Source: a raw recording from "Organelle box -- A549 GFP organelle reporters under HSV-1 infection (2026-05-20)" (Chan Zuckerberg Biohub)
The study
Live A549 human lung adenocarcinoma cells, each well carrying one of eight GFP-tagged organelle markers, were left uninfected or given mCherry-tagged herpes simplex virus 1 at MOI 3 and imaged by spinning-disk confocal every 3 hours. The collection pairs organelle reporters with label-free phase, nuclear and virus signals.

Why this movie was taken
It is one field of the uninfected control for the RAB11A marker (well D5, 9 fields; the infected well C5 has 16). Fields of one well may overlap and are not independent replicates. Four panels show one field: top left, GFP-tagged RAB11A (recycling endosomes), a maximum projection that may not span the cells' whole depth; top right, phase reconstructed from brightfield, one plane; bottom left, the virus's mCherry channel, which would report infected cells, one plane; bottom right, Hoechst (DNA), one plane. Scale 0.349 µm per pixel. Only 8 frames, at 0, 3, 6, 9, 12, 15, 18 and 21 h after virus was added to the infected wells; cells can move, divide or detach unseen between frames. Fluorescence is reduced in size and shown at fixed contrast with gamma 0.7; the brightest parts can saturate. Bleaching, drift and focus are uncorrected.

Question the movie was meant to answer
Without virus, what do the RAB11A signal, cell shape, cell coverage and nuclei do over 21 h, as a baseline for the infected well?

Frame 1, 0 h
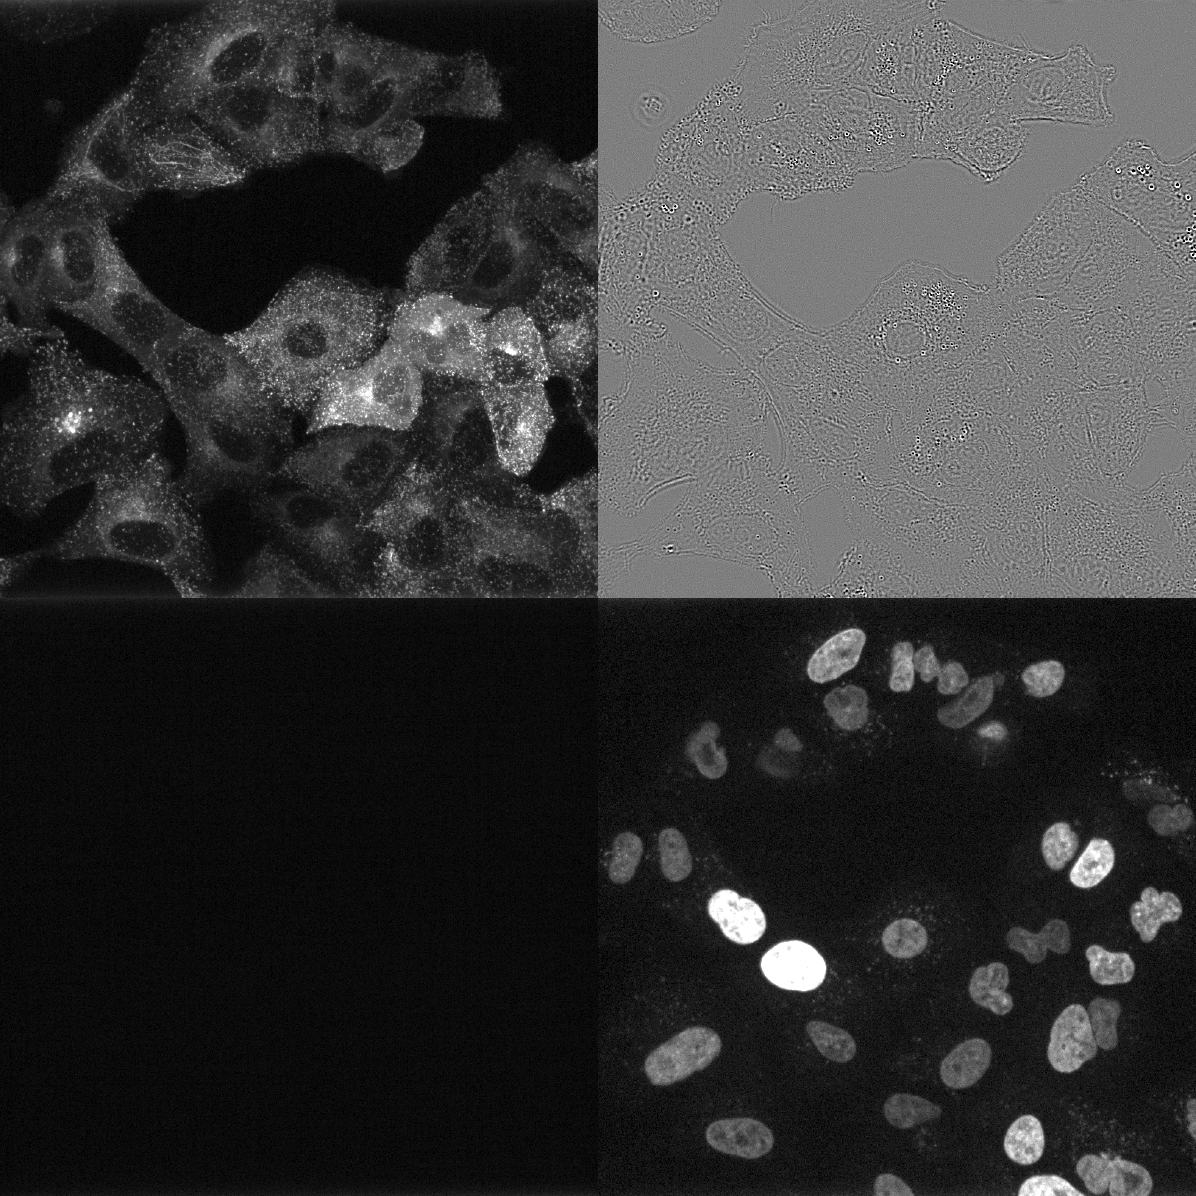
These are A549 lung carcinoma cells, an epithelial line that spreads, adheres to its neighbours and crawls into open space. RAB11A is a small GTPase that, when GTP-bound, recruits motors and tethering factors to recycling endosomes, which return internalised receptors and adhesion proteins to the plasma membrane. In other cells these endosomes often gather near the centrosome and send carriers outward. Knockdown work implicates Rab11 in HSV-1 envelopment (PMC8262985), so this uninfected field tests how far the compartment, cell shape and nuclei change on their own over 21 h.

At the start the cells form a living, incomplete sheet around a large cell-free gap, with thin, spread margins facing it; about a quarter of the field is bare. RAB11A puncta are scattered through the cytoplasm out to the cell edges, while nuclei appear as dark ovals. Several cells also hold a dense juxtanuclear cluster, probably the pericentrosomal recycling compartment, and two neighbours at the gap's upper-left margin carry long RAB11A strands, either endosomal tubules or folded membrane. Reporter brightness differs severalfold between neighbours, probably from unequal expression, so it does not directly measure recycling activity. Nuclei range from smooth ovals to lobed forms, and two beside the gap are exceptionally bright with Hoechst, perhaps through higher DNA content or dye uptake. I see no clear mitotic figure. The mCherry channel is empty, as expected without virus.

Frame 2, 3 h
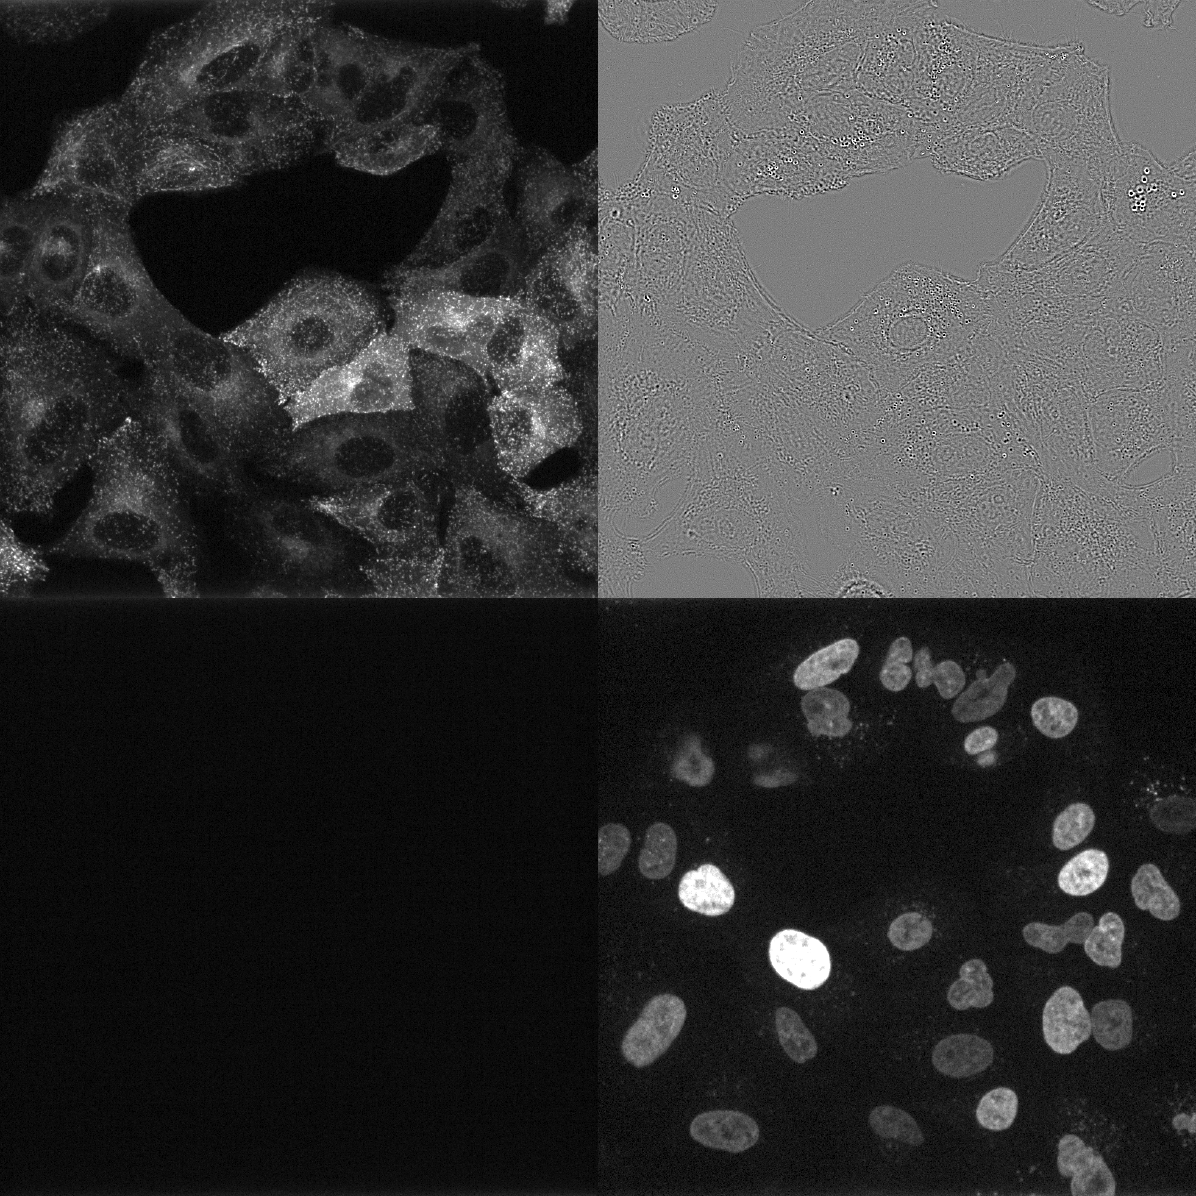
The cells are joining the sheet around the gap. Cells of the upper group and the right-hand group have crawled and spread toward each other until their margins meet, turning an open inlet into an enclosed hole. Their nuclei moved with them, so whole-cell migration contributes as well as spreading. The narrow slits in the lower left have also shrunk. I see no clear mitotic figure or obvious rise in nuclear number, so division is not needed to explain this coverage. The smooth, concave margins of the hole suggest tension, perhaps from actomyosin, which is unlabelled.

RAB11A endosomes remain scattered to the cell edges, including in the bridging cells. The dense cluster in the lower-left cell has become more diffuse, while a cell beside the hole now shows a compact juxtanuclear focus. Without virus, then, this compartment can apparently rearrange within 3 h, although cell height could contribute. Several lobed nuclei have changed outline, probably from deformation or rotation during migration. mCherry remains absent.

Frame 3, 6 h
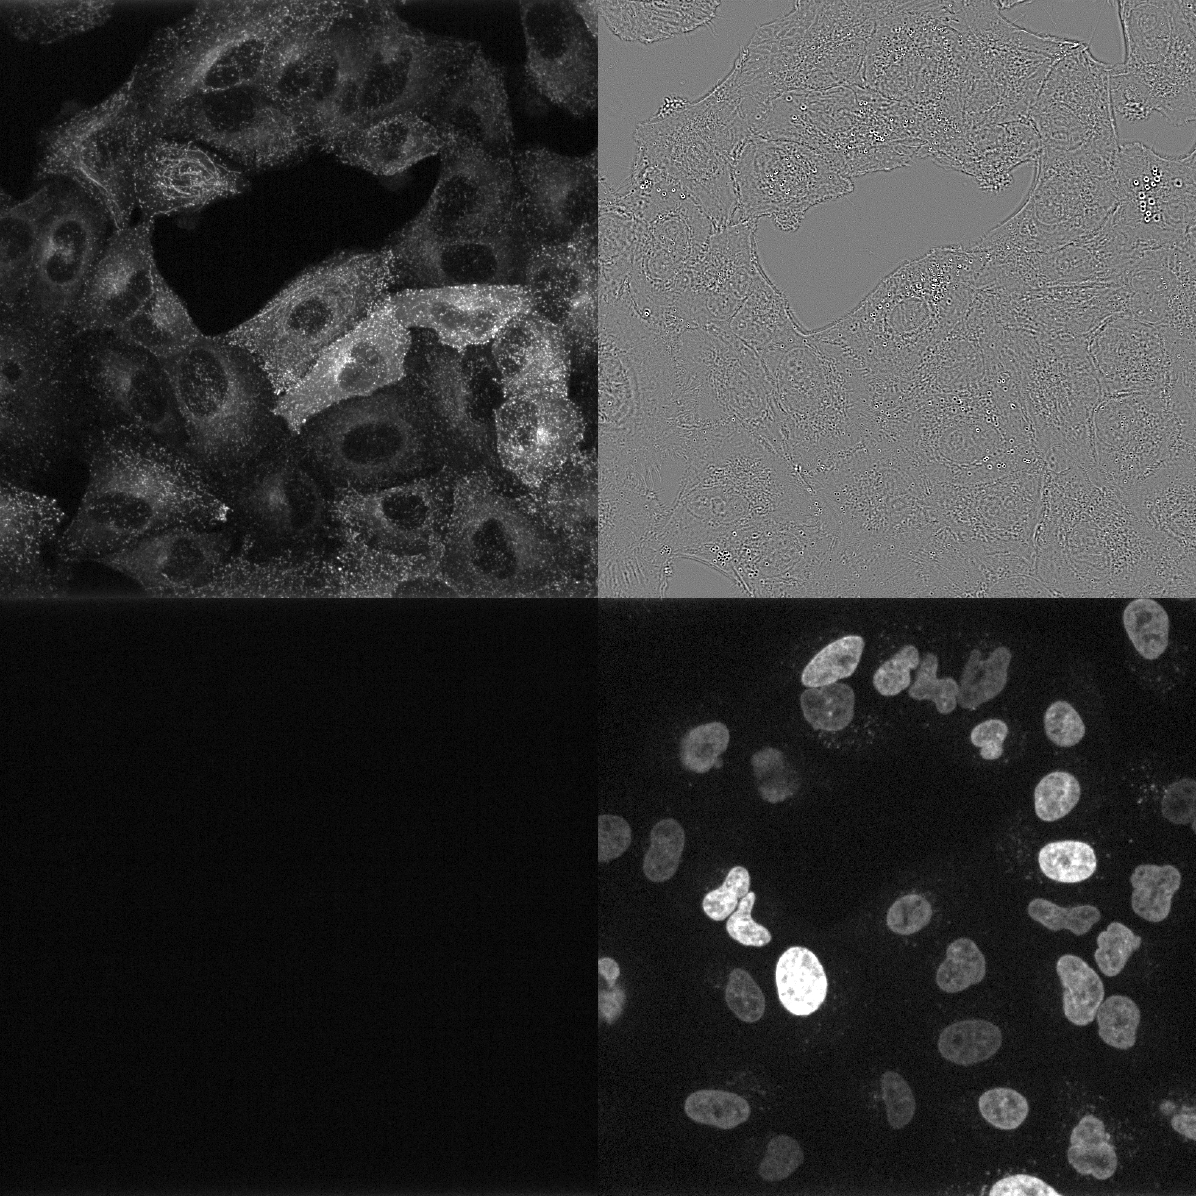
One cell beside the hole has probably divided. Its single bright nucleus at 3 h is replaced by two smaller nuclei of similar brightness, side by side in two smaller, already flattened cells. Mitosis itself fell between frames. That nucleus's brightness could have reflected replicated DNA, though the even brighter neighbouring nucleus remains single. The mother held the compact RAB11A focus noted at 3 h. In other cells, RAB11 endosomes associate with the centrosome, so the focus may have been linked to preparation for division. Other cells, however, have held a juxtanuclear cluster since 0 h and still have one nucleus.

Cells also keep closing space: bare area falls from about 21% to 14% of the field as the main hole narrows and the small lower-right hole closes. Cells entering from outside the field add coverage too.

RAB11A stays mostly scattered. The cluster that a lower-right cell has carried since the start is now compact and star-like. In the strand-bearing cell at the hole's upper-left margin, which has contracted, the strands now curl tightly around the nucleus; they could be tubules or folded membrane. These changes occur without virus; mCherry remains absent.

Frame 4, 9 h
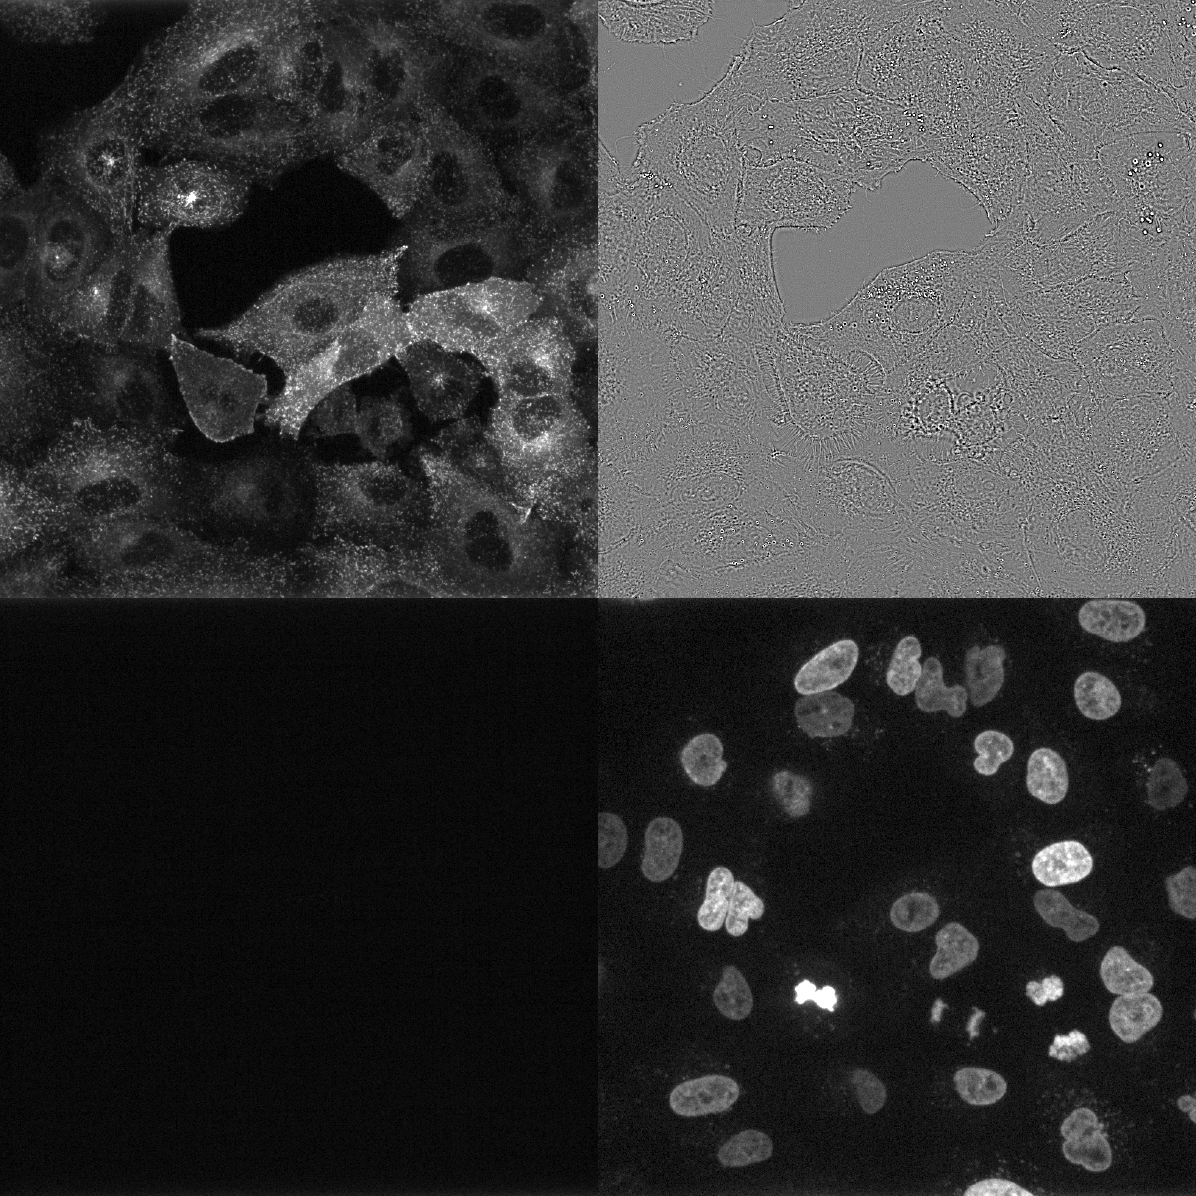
Several cells have entered or are passing through mitosis, so division now joins migration in filling the sheet. One nucleus has become two thin parallel chromatin plates, an anaphase figure in a blebbing cell. Another is probably now two separated condensed masses in telophase. The brightest nucleus has collapsed into a compact, bilobed mass as its cell pulls in, leaving fine retraction fibres. This is probably mitosis too, though death by condensation is not yet excluded. Their contraction opens small new gaps between neighbours.

RAB11A endosomes have gathered into star-shaped juxtanuclear foci in several cells, notably the contracted cell beside the hole, whose curved strands are gone, and its strand-bearing neighbour. The radial pattern suggests dynein-driven transport along microtubules to the centrosome. Many of these cells have interphase nuclei, so such foci are not specific to division. One clear star and one fainter cluster instead lie beside the two telophase masses, so foci can also form as cells leave mitosis. In HeLa cells the RAB11 effector FIP3 likewise moves from cytosol to a compartment over the centrosome between metaphase and anaphase (PMC3310825).

Cells advancing from the right narrow the main hole, while the upper-right gap closes. mCherry remains absent, so all this is uninfected behaviour.

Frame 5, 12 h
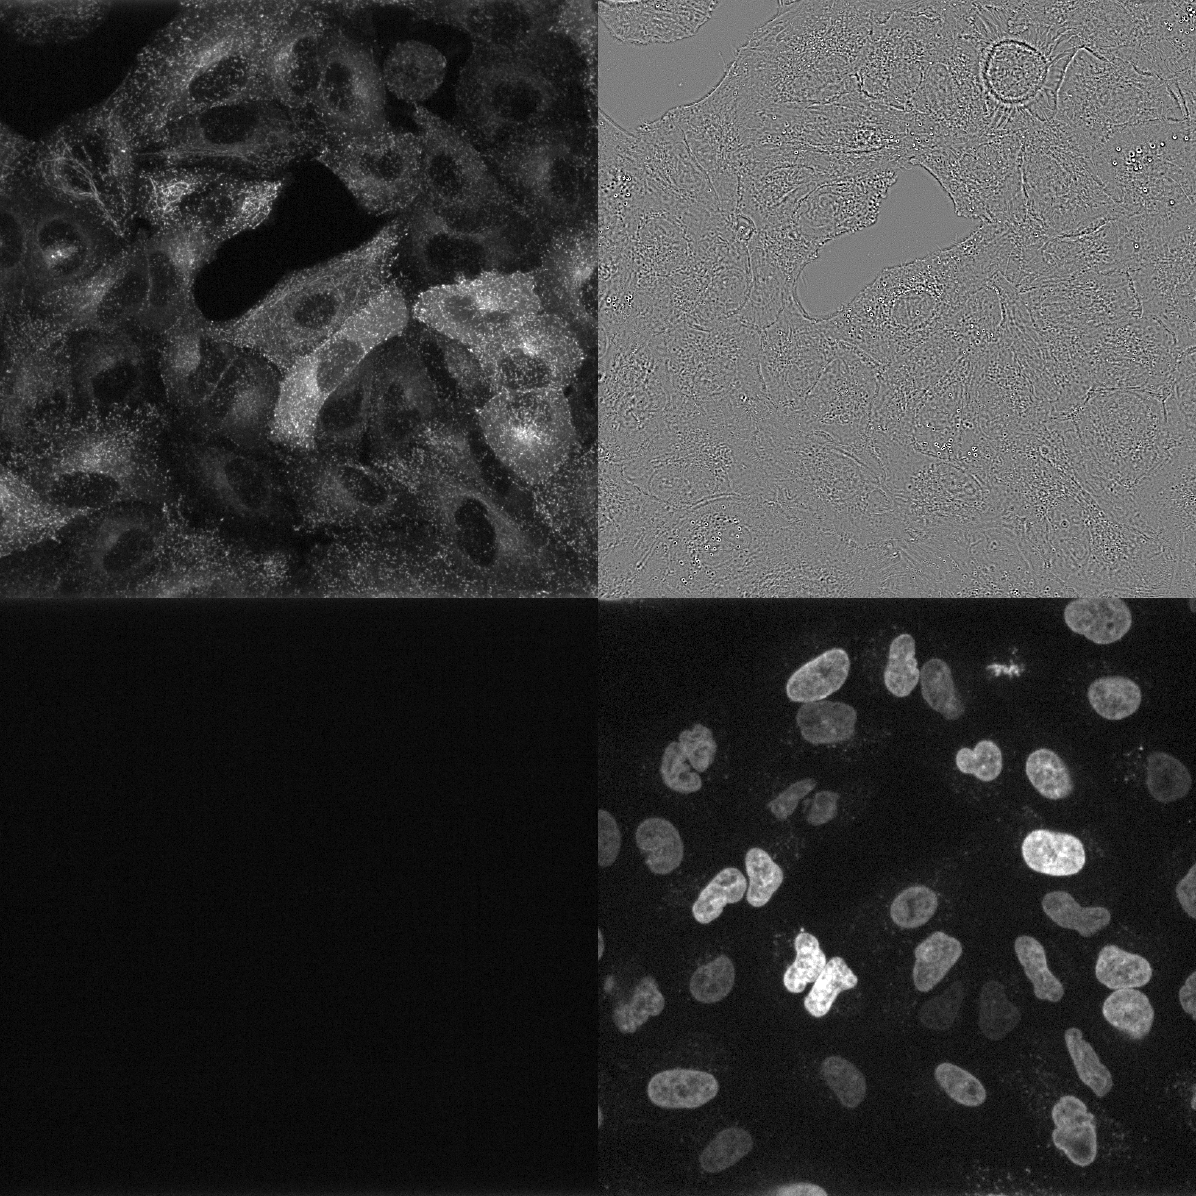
The divisions seen at 9 h have finished. The anaphase plates, the two condensed masses and the bilobed mass have each become a pair of decondensed nuclei in respread cells, so the brightest cell was in mitosis and I can drop death as an explanation. These daughters refilled the ground around them, and the main hole has narrowed again. Another cell, near the top, has rounded up on retraction fibres with its chromosomes in a metaphase plate; its RAB11A is dispersed as fine puncta, without an obvious polar focus.

The two cells with the sharpest RAB11A stars at 9 h have lost them. Their endosomes again form strands or a loose network, as they did at 0 h, and each single nucleus is replaced by a close pair. These are probably daughters, though deep lobing is possible: the nucleus of the cell beside the hole already looked two-part at 0 and 3 h. If both divided, a star preceded division here. The link is loose, because the left-hand cell and several bright cells at the right have carried a cluster in every frame since 0 h, or nearly so, and keep one nucleus. mCherry remains absent.

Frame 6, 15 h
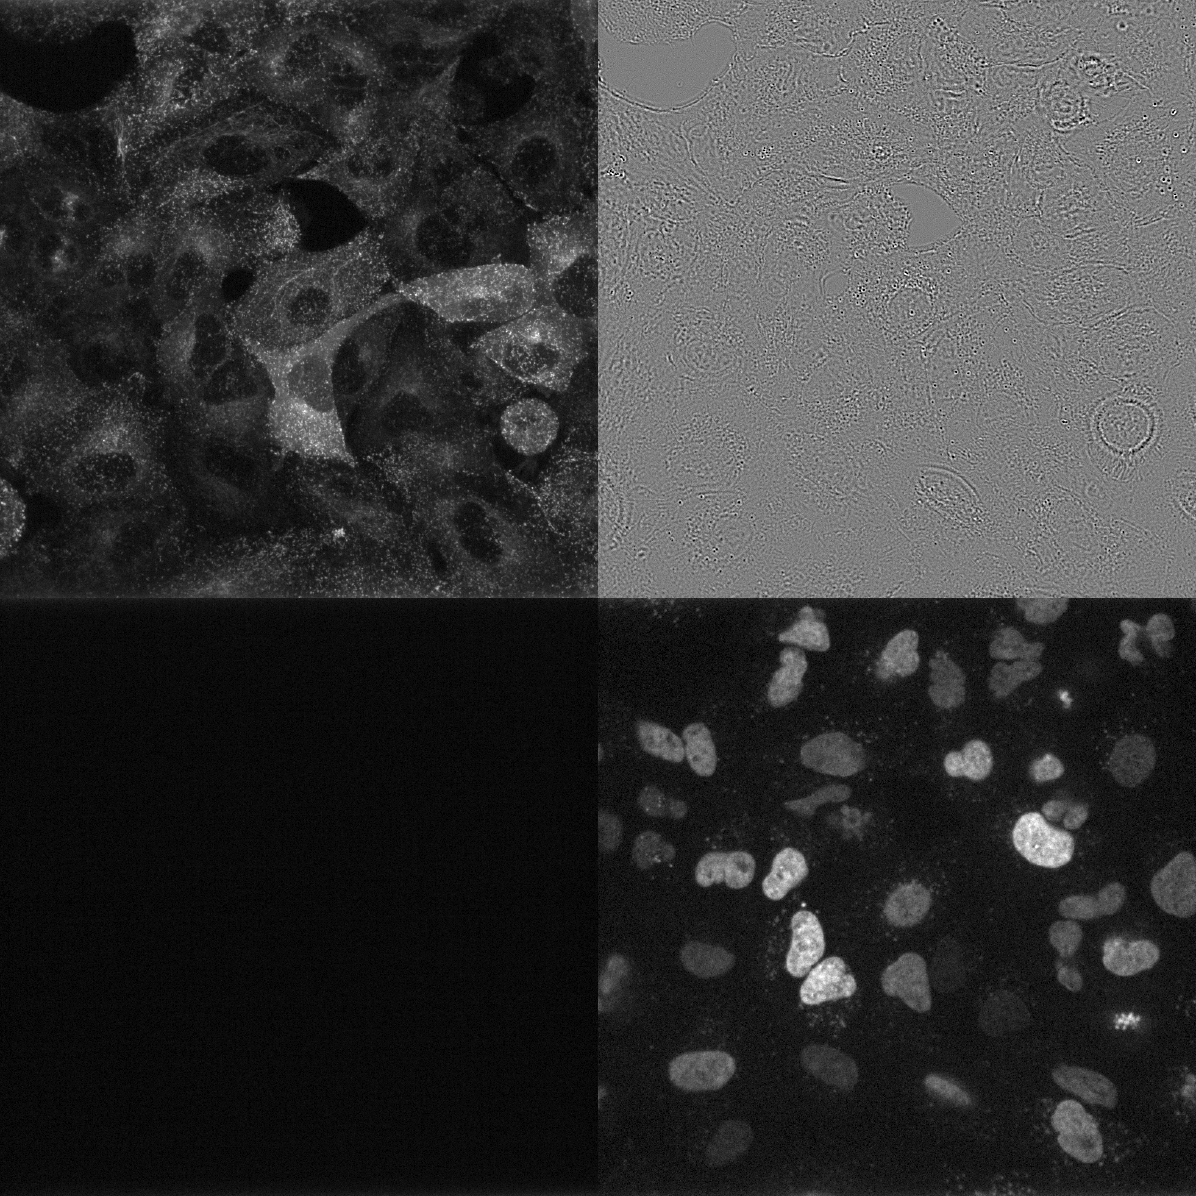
The sheet is still closing by migration and division. Cells have met across the middle of the main hole, leaving a small opening and a tiny separate one, and the gap at the upper left has become smaller and more rounded. The earlier metaphase cell has respread, and a pair of nuclei now lies where its plate was. More divisions passed unseen: a single nucleus to the right of the hole has become two of about half its area, and the bright oval nucleus near the top is probably now a pair.

The lower-right cell with a star-shaped focus at 12 h is now round on retraction fibres with a metaphase plate, and its endosomes are dispersed as puncta. The left-hand cell has also probably divided: two smaller nuclei replace one, each with a RAB11A cluster nearby. Both mothers had carried a cluster since 0 h, so it does not time the approach to mitosis. More simply, a standing pericentrosomal cluster disperses in mitosis and can reform in the daughters. The neighbour above the metaphase cell keeps its cluster without dividing.

Near the top right, a small condensed chromatin mass lies in one of two adjoining dim, contracted bodies. These could be sisters in late mitosis, but death is possible. mCherry remains absent.

